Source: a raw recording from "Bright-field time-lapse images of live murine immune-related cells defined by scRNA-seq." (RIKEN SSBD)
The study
The depositors filmed single live mouse cells in bright field, then isolated each with an automated cell picker and assigned its type by single-cell RNA sequencing. One set covers three cell lines (T cell, leukemia, hematopoietic progenitor); the other covers primary peripheral blood mononuclear cells (CD4+ T, CD8+ T and B cells).

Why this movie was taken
It is one of many in a collection pairing label-free movies with sequencing-defined cell types; it was not chosen for a particular event. It shows one primary blood B cell. No treatment, stimulus or control is recorded; medium, temperature and substrate are unknown. Images are greyscale transmitted light, one focal plane, 20x objective (Nikon Ti2-E). Brightness is optical contrast and depends on focus, not a reporter. There are 30 frames, 1 min apart, 0 to 29 min. The single panel is a 32 x 32 µm crop, enlarged 4x (0.08 µm per pixel as shown) with fixed contrast and no frames dropped or averaged. The crop appears to be re-centred on the cell in each frame (inferred), so travel cannot be measured from its position. Any other cell in view is of unknown type.

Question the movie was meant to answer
No specific question is recorded; what can be seen of this cell's shape, outline and internal contrast over 29 min, and do they change?

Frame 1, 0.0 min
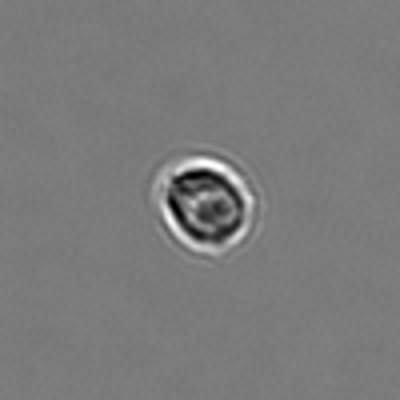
This is a single mouse B cell from blood, identified afterwards by its transcriptome. A circulating B cell is typically small and quiescent: a nucleus of condensed chromatin nearly fills it, leaving a thin shell of cytoplasm with a few mitochondria beneath an actin cortex. Cortical tension keeps such a cell rounded, while local actin assembly or weakening of the cortex's hold on the membrane can push out ruffles, microvilli or blebs. In other work, antigen or chemokine makes B cells spread or polarise and crawl; no stimulus is recorded here, so the movie mainly asks how steadily an isolated cell holds its form over half an hour.

At the start the cell is compact and intact, roughly 6–7 µm across and slightly oval, as expected for a small, unactivated lymphocyte, though size alone does not prove quiescence. Its smooth, continuous edge shows no spread lamella or long uropod. One end is more angular, with a weaker bright rim and faint contrast just outside it, possibly a thin membrane protrusion or a tilted edge. The mottled interior probably reflects clumped chromatin and crowded organelles, but without a label the nuclear boundary cannot be assigned, and the dark rim is largely refraction at the cell's curved edge.

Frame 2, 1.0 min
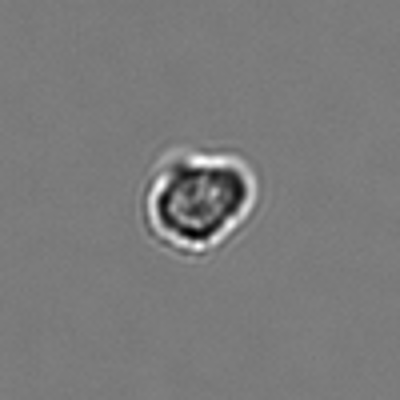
Within one minute the B cell has reshaped its outline, so its surface is more dynamic than the smooth oval first suggested. It is now blunt and angular, with two flattened sides meeting at rounded corners. Its footprint is also roughly 15% larger than before, so the cell has flattened or spread slightly, or turned a broader face to the lens; swelling cannot be excluded, because height is not seen. Remodelling of the actin-myosin cortex works on this timescale and is a likely cause: stiffer or more contracted stretches would flatten while softer ones bulge.

The weak-rimmed end seen earlier is now a clearer break in the bright rim, with a low, pale bulge outside it. That favours a thin protrusion, such as a small ruffle or shallow bleb, over a merely tilted edge, though it cannot be told which.

The mottled interior is also rearranged. Organelles or nucleus may have shifted, but a loosely attached cell that rolled would present a new profile and new internal texture too, and one focal plane cannot separate these.

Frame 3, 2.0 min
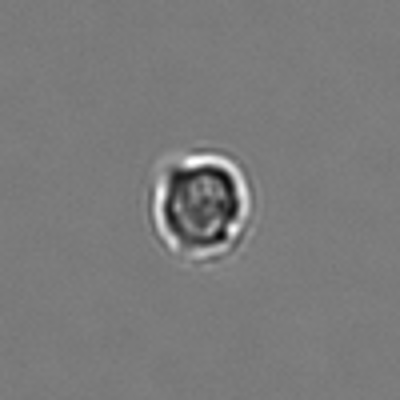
The B cell has relaxed toward a rounder form: the blunt corners and flat sides of a minute ago have mostly gone, and the outline is now a slightly tall oval with a marginally smaller profile. Such quick reversal suggests brief, local changes in cortical tension, with the actin-myosin cortex pulling the cell back toward round, rather than a commitment to spreading or polarising. A small volume loss cannot be inferred, because tilt or focus could also shrink the profile.

The break in the rim stays at the same corner, although the pale bulge beyond it is fainter, so the protrusion may be flattening or partly withdrawing. Its fixed position argues against a large roll and makes internal rearrangement somewhat likelier as the reason the mottling changed again, though a modest tilt remains possible.

On the opposite side, a small dark spot now abuts a bright point at a slight kink, and the rim weakens farther along. This could be a local fold, a small protrusion or an organelle near the membrane.

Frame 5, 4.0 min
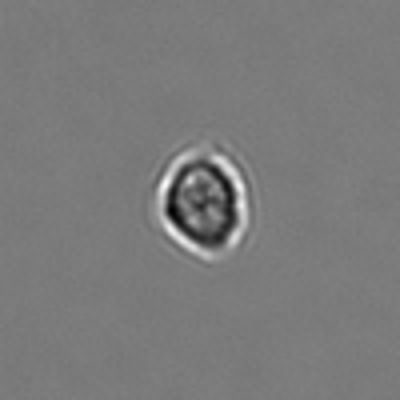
The B cell keeps reshaping, so the rounding at 2 min was a brief pause, not a return to a stable sphere. By 3 min it had a broad, smooth dome tapering to a narrow, blunt end, with several breaks in the rim and a faint projection on one flank. By 4 min the projection and most breaks are gone, and the cell is a smoother, lemon-like oval, roughly 7 by 5.5 µm, with one flattened side and a weak rim at both tips.

Longer in one direction and narrower in the other, the cell has probably redistributed its volume. Shifting actin-myosin tension could do this, with small ruffles or blebs forming where the cortex is weak and retracting within a minute. No front or tail persists, so this is not yet polarisation.

The original rim break vanished from its corner by 3 min, which weakens my earlier argument against rolling; a turning, non-spherical cell could also explain part of the new outline and mottling.

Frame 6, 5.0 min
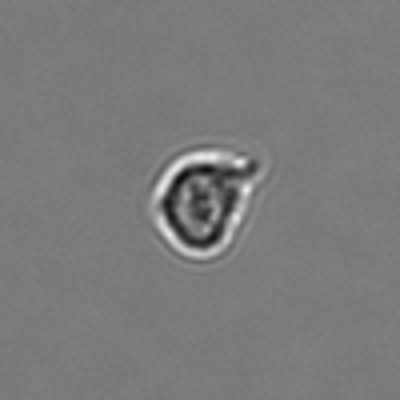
The B cell has pushed out its first distinct projection, a blunt finger roughly 2 µm long and 1 µm wide. It arises from the shoulder of a cell that was a smooth oval a minute ago. The finger's dark core runs straight into the cell's dark margin, so it is probably cytoplasm-filled rather than attached debris. Extension of at least 2 µm within a minute fits actin-driven pushing, or cortical contraction forcing cytoplasm through a weak spot. The narrow shape argues against a simple round bleb.

The flank below the finger is now straight and slants toward the opposite end, giving the cell a lopsided teardrop shape, as if its membrane and cortex were drawn toward the finger's base. The finger could be an exploratory pseudopod, or a uropod-like tail held at an adhesion. Without travel data, front and rear cannot be told apart. Rolling might have exposed a projection hidden above or below focus, but the reshaped flank favours real deformation.

The cell is now clearly asymmetric, though one frame does not establish lasting polarity. The interior's darker centre and paler surround cannot be assigned to the nucleus.

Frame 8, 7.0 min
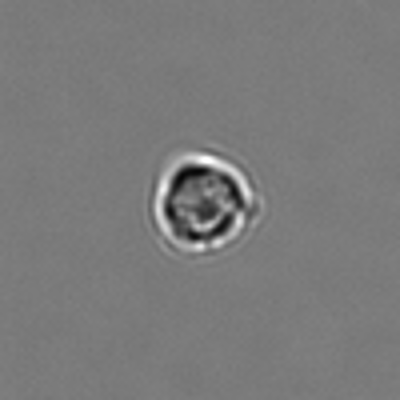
The B cell has withdrawn its finger and pulled back toward a compact form, so the projection was a brief excursion rather than the start of lasting polarity. The finger is gone by 6 min, leaving an oval cell with a notch on one flank, a shallow indentation on the other and two rounded regions inside. By 7 min this faint waist has also gone and the cell is nearly round, about 6 µm across. Actin disassembly in the finger plus actomyosin tension probably drew its cytoplasm back, and uneven contraction around the cell could explain the short-lived waist. Its rapid loss argues against division.

At 7 min a small, pale bulge crosses a break in the rim on the flank that bore the finger, probably a new ruffle or bleb. It was not distinct at 6 min, so it is unlikely to be a simple remnant, though a turning cell could have hidden a projection. The bright arc inside the opposite margin could mark an internal boundary, but cannot be assigned to the nuclear envelope.

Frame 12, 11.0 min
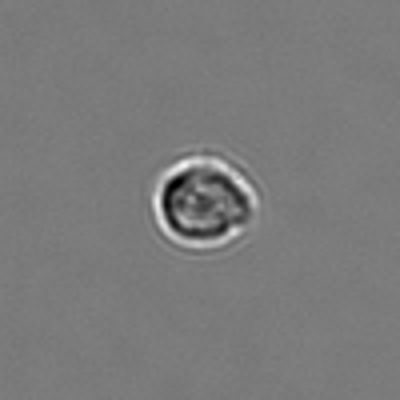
The B cell is protruding repeatedly from one flank, so a preferred site may be emerging. The bulge is gone at 8 min, leaving a smooth oval. By 9 min a pale, ruffled projection breaks the rim on the same flank, and by 10 min it is a fan roughly 2–2.5 µm long, with the adjoining sides drawn toward its base. Its low contrast suggests a thin sheet, probably an actin-rich ruffle or small lamellipodium, unlike the denser finger at 5 min.

By 11 min the fan is gone and that end is a blunt snout with a notch beside it. The cell's dark margin now runs into the snout, so either cytoplasm flowed into the protrusion's base or contraction pulled the sheet back into the body.

My 7 min dismissal of polarity was too firm: recurrence here fits weak, unstable polarity, although rolling could have hidden the site at 8 min. The dark internal line seen only then could be a nuclear cleft or surface fold.

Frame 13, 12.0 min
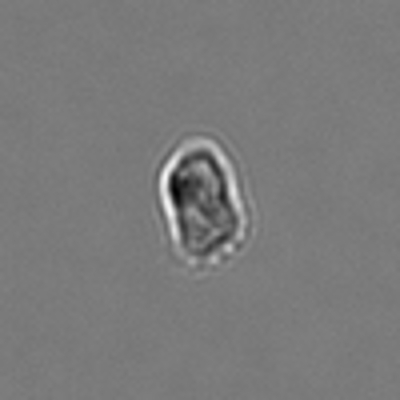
The B cell has stretched into its most elongated form so far, about 8.5 by 4.5–5 µm, from a rounder body with a snout at 11 min. It has narrowed as it lengthened, which fits redistribution of volume, probably by actomyosin contraction along the flanks with extension at the ends. The new long axis lies well away from the direction of the snout, so either the cell has redirected its protrusion or it has turned. Tilt alone seems unlikely to produce all of this new length.

The two ends now differ. One is smooth and rounded, while the other is blunt and has a beaded rim, with tiny dark projections between bright points. These could be microvilli, small ruffles or retraction fibres at a weak attachment, so front and rear remain unassigned. Darker material lies toward the smooth end and paler, streaked material toward the beaded one, possibly reflecting nuclear displacement, though no nuclear boundary is clear.

The shifted axis weakens my suggestion of a preferred protrusion site.

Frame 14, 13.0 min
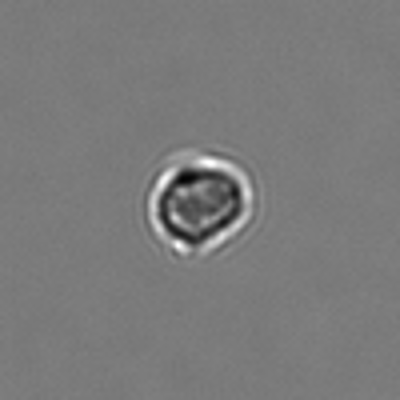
The B cell has drawn its long body back into a compact, slightly oval form within a minute, so the elongation at 12 min was another brief excursion rather than the start of sustained polarity. It is now about 7 by 5.5–6 µm, having shortened by roughly a sixth while widening. Its projected area changed much less than its length, which fits volume redistribution under renewed cortical actomyosin tension. A long cell tipping partly on end could also look shorter, so rotation may contribute.

The beaded projections are gone, and that end now tapers to a small point with a break in the rim. The point may be a retraction remnant or a lingering attachment, though the new outline makes identity uncertain. Near the opposite end, a faint, pale cap crosses another rim gap above a dark patch, probably a shallow bleb or thin ruffle.

The mottled interior now looks more centred, bordered in part by a pale line. This is compatible with the nucleus recentring, but the line could equally be refraction at the cell's steeper edge.

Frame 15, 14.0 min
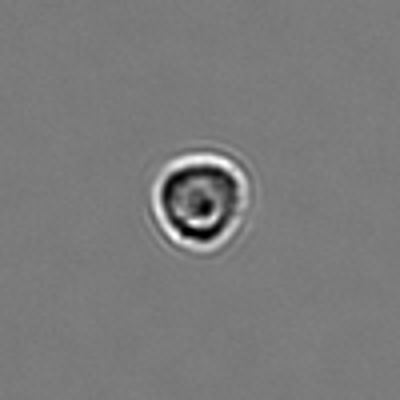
The B cell has continued to round up, completing the retraction that began after its elongation at 12 min. It is now about 6 µm across in both directions, with a smooth, slightly tapered outline. The pointed tip and pale cap of a minute ago are gone, and the rim is nearly continuous, as expected if cortical actomyosin tension pulled both protrusions back into the body. The tip probably was not a firm, lasting attachment.

The smaller profile and heavier dark margin fit a cell that has become taller with steeper sides, though a focus shift would look similar, so volume loss cannot be inferred. One flank still has a weak, slightly beaded rim, possibly a patch of small ruffles or microvilli.

A compact dark spot has appeared inside, edged by a bright crescent toward the tapered end. It could be a surface pit or fold, a protrusion seen end-on, a nuclear cleft or a vesicle. A turn of the cell could also have brought it into view.

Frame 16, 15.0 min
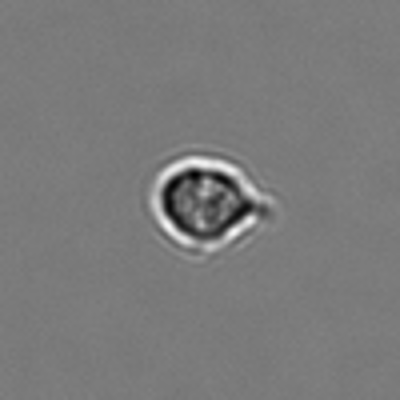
The B cell has left its rounded state within a minute and become a teardrop, tapering to a narrow tip, so rounding was again only a pause. The body is still about 5.5–6 µm across, but its two sides now run nearly straight into a dark neck. Beyond it lies a fainter knob roughly 1–1.5 µm long, probably thin, with a little cytoplasm in it. Straight, converging sides suggest membrane and cortex under tension toward the tip, as with a uropod-like tail or tethered attachment, though actin-driven extension could also produce it.

The tip emerges close to the weak, beaded rim seen on that flank at 14 min, which supports local ruffling or a weak cortex there. However, the compact internal spot and bright crescent have vanished. If that spot was a protrusion seen end-on, the cell may simply have tipped and brought it into profile, in which case part of the apparent rounding was tilt. Neither reading is settled.

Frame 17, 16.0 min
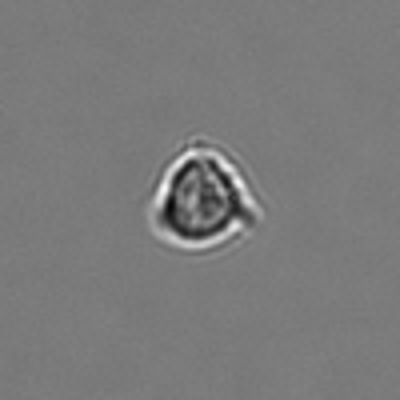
The B cell now protrudes from two opposite flanks at once, so the single-tailed teardrop of 15 min has not matured into stable polarity. The earlier tip persists at nearly the same place, but its narrow neck and knob have become a broader wedge about 1.5 µm long. On the opposite flank, a small grey bulge interrupts the rim where the edge was smooth a minute ago. Between them the body has drawn up into a blunt apex with fairly straight sides, while the far side stays rounded.

Competing patches of actin assembly or weak cortex, with tension between them, could make this triangular form; weak attachments at the corners are also possible. The new opposite bulge makes tipping alone a poorer explanation, although rotation may contribute.

The interior is now split by a lengthwise streak running from the apex, with darker material on the wedge side. This could be a nuclear cleft or a surface fold, and the nucleus still cannot be outlined.

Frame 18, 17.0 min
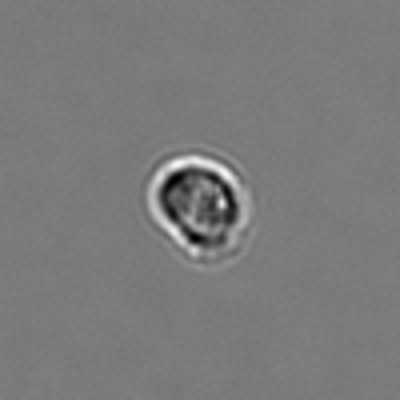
The B cell has withdrawn both opposing protrusions within a minute and rounded off its blunt apex, so the triangular form was another short-lived balance of competing pushes and pulls. It is now a tilted oval, roughly 7 by 5.5 µm, with a smooth, strong rim around most of one end. Cortical actomyosin tension probably drew the wedge and bulge back into the body.

The opposite end, beside the former wedge site, is already less settled: its rim is faint and beaded, with a low, pale fringe outside a dark margin. This is probably a shallow ruffle or bleb, though a tilted edge could look similar.

A pale streak divides the interior, as it did a minute ago, but the mottling around it matches the earlier pattern no better than patterns from minutes apart. The streak therefore cannot serve as a landmark, and a turn of the cell remains possible; a nuclear cleft or surface fold could give such a streak. A new bright point inside the former wedge flank could be a membrane fold left by retraction, or a vesicle.

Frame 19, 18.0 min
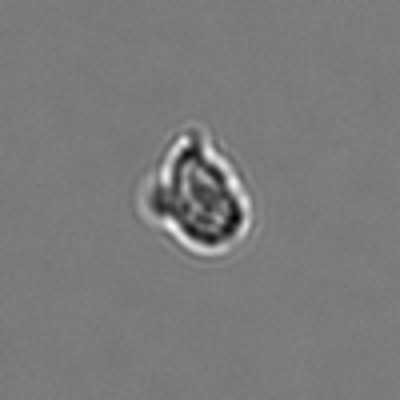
The B cell has broken out of its oval again, pushing out two protrusions within a minute while its body narrows. One end is drawn into a tapering tip, making the cell about 8.5–9 µm long, and a stubby knob roughly 1–1.5 µm long emerges from one flank. The dark margin runs into both, so each probably contains cytoplasm. Local actin assembly, or contraction squeezing cytoplasm through weak cortex, could produce them; the knob's broad, pale border would also suit a bleb or a ruffle partly out of focus.

Both arise where the edge was smooth at 17 min, whereas the formerly beaded, fringed end now has a firm, rounded rim. Active and quiet regions have therefore apparently swapped, which fits shifting, competing sites rather than stable polarity, unless the cell turned.

The dividing streak and bright point are gone, replaced by a pale arch around a darker centre. Nuclear deformation or rotation could explain this.

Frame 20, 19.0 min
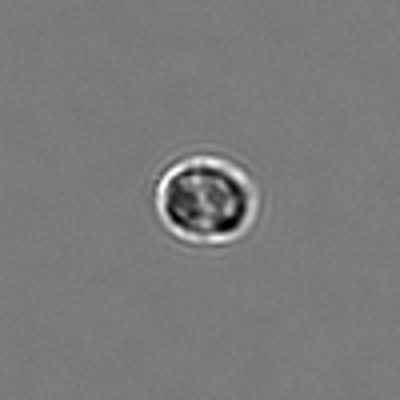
The B cell has pulled both protrusions fully back within a minute and rounded into a smooth oval, roughly 7 by 6 µm, with one of its most continuous rims so far. The tapered tip and the flank knob pointed in very different directions, so a single turn would be unlikely to hide both, which makes real retraction the better explanation. Cortical actomyosin probably drew their cytoplasm back, shortening the body along the old tip axis and broadening it across. Neither site left a visible tether, which argues against firm adhesion there.

The edge is nearly quiet, with only a slightly weaker, broader rim at one end, perhaps a tilted edge. Earlier rounded phases ended within a minute or two, so this may be another pause.

A pale oblique streak again divides the interior, now between two darker regions. It resembles the streak at 16–17 min and could be a recurring nuclear cleft, but its identity cannot be traced through 18 min, and a surface fold would look similar.

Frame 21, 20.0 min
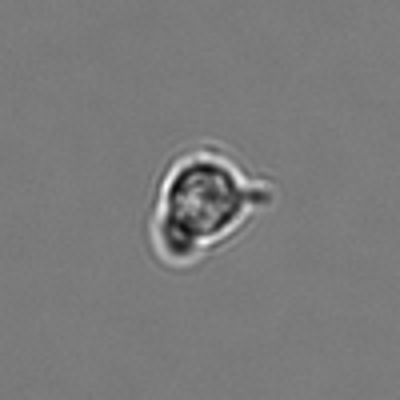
The B cell has broken its quiet phase by pushing out two very different protrusions within a minute, so the smooth oval at 19 min was indeed only a pause. A thin, dark finger, roughly 2 µm long and under 1 µm wide, emerges where the rim was already weak and broad. That site may have been a protrusion beginning, rather than merely a tilted edge. Its narrow shape fits actin-driven extension or a membrane tether under tension.

Well away from it, a rounded lobe about 2 µm across bulges from a previously firm edge. A bleb or broad pseudopod filled by contraction-driven cytoplasm would fit. A dark curved boundary separates the lobe from the round, mottled body; it could be residual cortex, the edge of the nucleus or a membrane fold. The straight flank between the two suggests tension.

The lobe is the bulkier end, but front and rear remain unassigned. The dividing streak has again been lost, and rotation may contribute.

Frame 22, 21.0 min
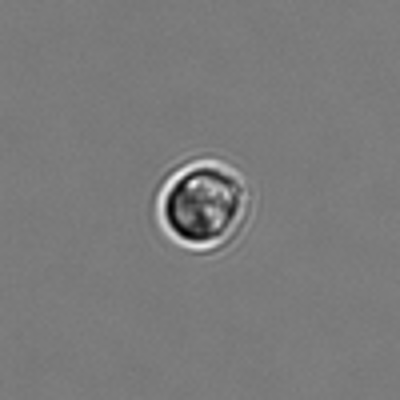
The B cell has withdrawn both the finger and the lobe within a minute and rounded up to about 6 by 5.5 µm, repeating the extend-and-recover cycle of 18–19 min. This is its smallest footprint so far, over a quarter less than a minute ago with the protrusions included. A taller, more rounded body would fit, but height and volume are not seen. Cortical actomyosin tension probably drew the cytoplasm back into the body, with actin disassembly helping the finger collapse. The two were well separated around the cell, so one turn is unlikely to have hidden both.

Recovery is uneven. Where the lobe stood, the edge is smooth and firm, as if a continuous cortex had been restored. Near the finger's former base, the rim is faint and interrupted by tiny dark and bright points, probably a retraction remnant, small folds or a fresh ruffle. The neighbouring flank also has a weak rim, so slight tilt may contribute.

The curved boundary beside the lobe vanished with it, which makes a fold or residual cortex somewhat likelier than a nuclear edge. Coarser dark patches and a bright spot now mark the interior, compatible with nuclear movement, rotation or a focus change.

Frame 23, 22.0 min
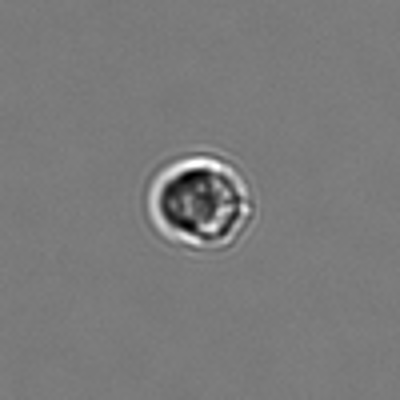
The B cell has stayed mostly compact this minute instead of launching another large excursion, but one spot on its edge remains active. It has lengthened slightly, to about 6.5–7 by 6 µm, and two flattened stretches of margin now meet at a blunt corner, where a dark point breaks the rim beside a bright spot. This lies close to the faint, speckled edge left by the finger at 21 min, so a retraction remnant or renewed small ruffle is now likelier there than simple tilt. The straight sides suggest cortical tension focused on the corner, perhaps through a weak attachment, though actin pushing outward could also make it.

Inside, a short dark strand runs inward from the corner, perhaps a membrane fold or an end-on view of the protrusion. Darker material now lies mostly away from the corner, bordered by a pale crescent. The nucleus may have shifted with cytoplasm gathering at the active end, but rotation could rearrange the mottling similarly.

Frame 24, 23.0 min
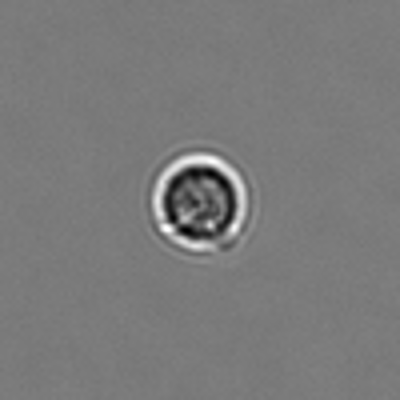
The B cell has rounded up again, reaching one of its most nearly circular outlines so far, about 6 µm across. The blunt corner and its inward strand have gone, and that flank now has a smooth, firm rim, so the 22 min corner was probably a brief ruffle or retraction remnant, not a lasting attachment. Even cortical actomyosin tension would draw both flattened sides into this curve; the heavy, uniform dark margin fits a taller, steeper-sided cell, though focus could contribute.

The surface is not wholly quiet. Partway round from the lost corner, a small grey crescent lies outside a gap in the rim, probably a thin ruffle or shallow bleb. Farther round, a bright point sits at a break in the dark margin, perhaps a membrane fold or tiny protrusion. These could be new sites, or the old one carried round by a turn of the cell.

The pale crescent inside has given way to finer, more central mottling, compatible with the nucleus recentring or with rotation.

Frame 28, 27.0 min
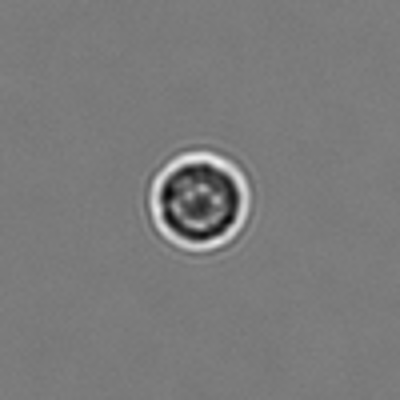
The B cell's body has stayed compact for about six minutes, its longest such spell so far, so the earlier pattern of large excursions, one every two to five minutes from 5 to 20 min, has given way to small, local protrusions. The crescent was gone by 24 min, leaving a smooth, slight oval. At 25 min a faint fringe roughened one end, probably a small ruffle. By 26 min a straight spike, roughly 2 µm long and well under 1 µm wide, stood on a neighbouring shoulder, thin enough to suggest a filopodium-like actin bundle or a membrane tether.

By 27 min the spike has gone and the cell is almost circular, about 6 µm across, with a continuous rim. Even cortical tension, with less bulk flow of cytoplasm, would fit; weaker attachment, fading motility or chance are also possible. A turn could have hidden the spike.

The interior pattern kept changing, now showing a dark centre ringed by bright points, so a compact outline has not fixed the contents in view. Moving organelles or a turning cell would both do this, and other B cells that stay round show the same minute-by-minute change.

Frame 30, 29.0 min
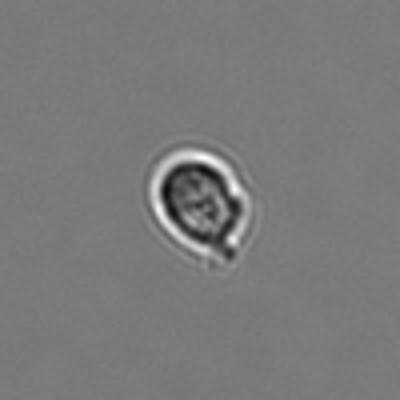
The B cell has ended its compact spell by rebuilding a large, lopsided shape, so fading motility at 27 min now looks unlikely. At 28 min it was only a slightly narrower oval, but one short arc of rim had broken into bright points. The internal bright spots and the pale arc below them stayed roughly in place, which favours a local surface change over a roll.

By 29 min a dark finger, about 1.5–2 µm long, and a blunt knob flank that region, joined by a straight edge, with a faint fringe beside the finger. The body has narrowed to about 5.5 µm and tapers toward the finger. Local actin assembly, or contraction pushing cytoplasm through weakened cortex, would fit; the straight edge suggests tension between the two.

Over 29 min the cell has cycled between rounding and protruding without lasting polarity. Front, rear, adhesion and the cause of this activity remain unresolved.

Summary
This blood B cell behaves as a small body under cortical tension that repeatedly lets out and recovers protrusions. Actin-myosin contraction probably keeps it round, while local actin assembly or cytoplasm squeezed through weak cortex pushes it out; no label tests this. It began as a smooth oval of 6–7 µm and by 1 min was angular with a footprint roughly 15% larger. It made a blunt finger at 5 min, a small bulge at 7 min and a thin fan by 10 min, then stretched to about 8.5 µm at 12 min and was nearly round by 14 min. A teardrop with a tail at 15 min became a two-sided form at 16 min. Paired protrusions at 18 and 20 min were each gone a minute later. The body stayed compact from 21 to 28 min, with only small ruffles and one spike, before a finger and knob appeared at 29 min. It neither divided nor kept a lasting front or tail.

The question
Yes, the cell's shape, outline and internal contrast all change. The movie answers this clearly for outline: compare the smooth oval at 0 min, the near-circle at 7 min with its flank bulge, the teardrop at 15 min, the finger plus lobe at 20 min, and the finger plus knob at 29 min. Paired protrusions lost between 18 and 19 min and between 20 and 21 min show best that the shape changes are reversible. Internal contrast is answered only partly: successive minutes look little more alike than distant ones, except at 27–28 min, when the pattern was partly kept. Nuclear movement, rotation and focus cannot be separated. Interiors also change within a minute in two B cells of the collection that stay mostly round, so this need not come from the shape changes. Those two kept their footprint within 2–3% scatter, against about 7% here, with only small, brief protrusions, so this cell is the restless one and cannot represent B cells. The movie cannot show travel, volume, adhesion or cause.

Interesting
1. Protrusions recur toward much the same side (5, 7, 9–10, 15–16, 20, 22 and 29 min), despite others elsewhere (16, 18, 20, 23, 25, 26 and 29 min). About half of the 17 sites counted lie within 45° of one direction, but random placement could give such clustering (p about 0.1). If real, it could mean weak internal polarity or an outside cue or attachment. Confidence is low, because the cell may turn. Measure protrusion angles in every frame of many cells, with centrosome and uropod markers to track rotation.

2. The cell paused between bouts: large excursions stopped from 21 to 28 min, then resumed. The spell is clear, but it may be chance or undersampling at one frame per minute. Film for hours at a few seconds per frame with a myosin or calcium reporter, and test for periodicity.

3. Protrusions differ in form: the 20 min finger is narrow and dark, while the lobe is broad and separated from the round body by a dark boundary. Actin-driven and pressure-driven extension may coexist, as in other migrating cells that form both kinds (PMC9337749), with the nucleus perhaps kept out of the lobe. Confidence is moderate for the forms, low for the mechanisms. Image actin, membrane and DNA in 3D, with Arp2/3, formin or myosin inhibitors.

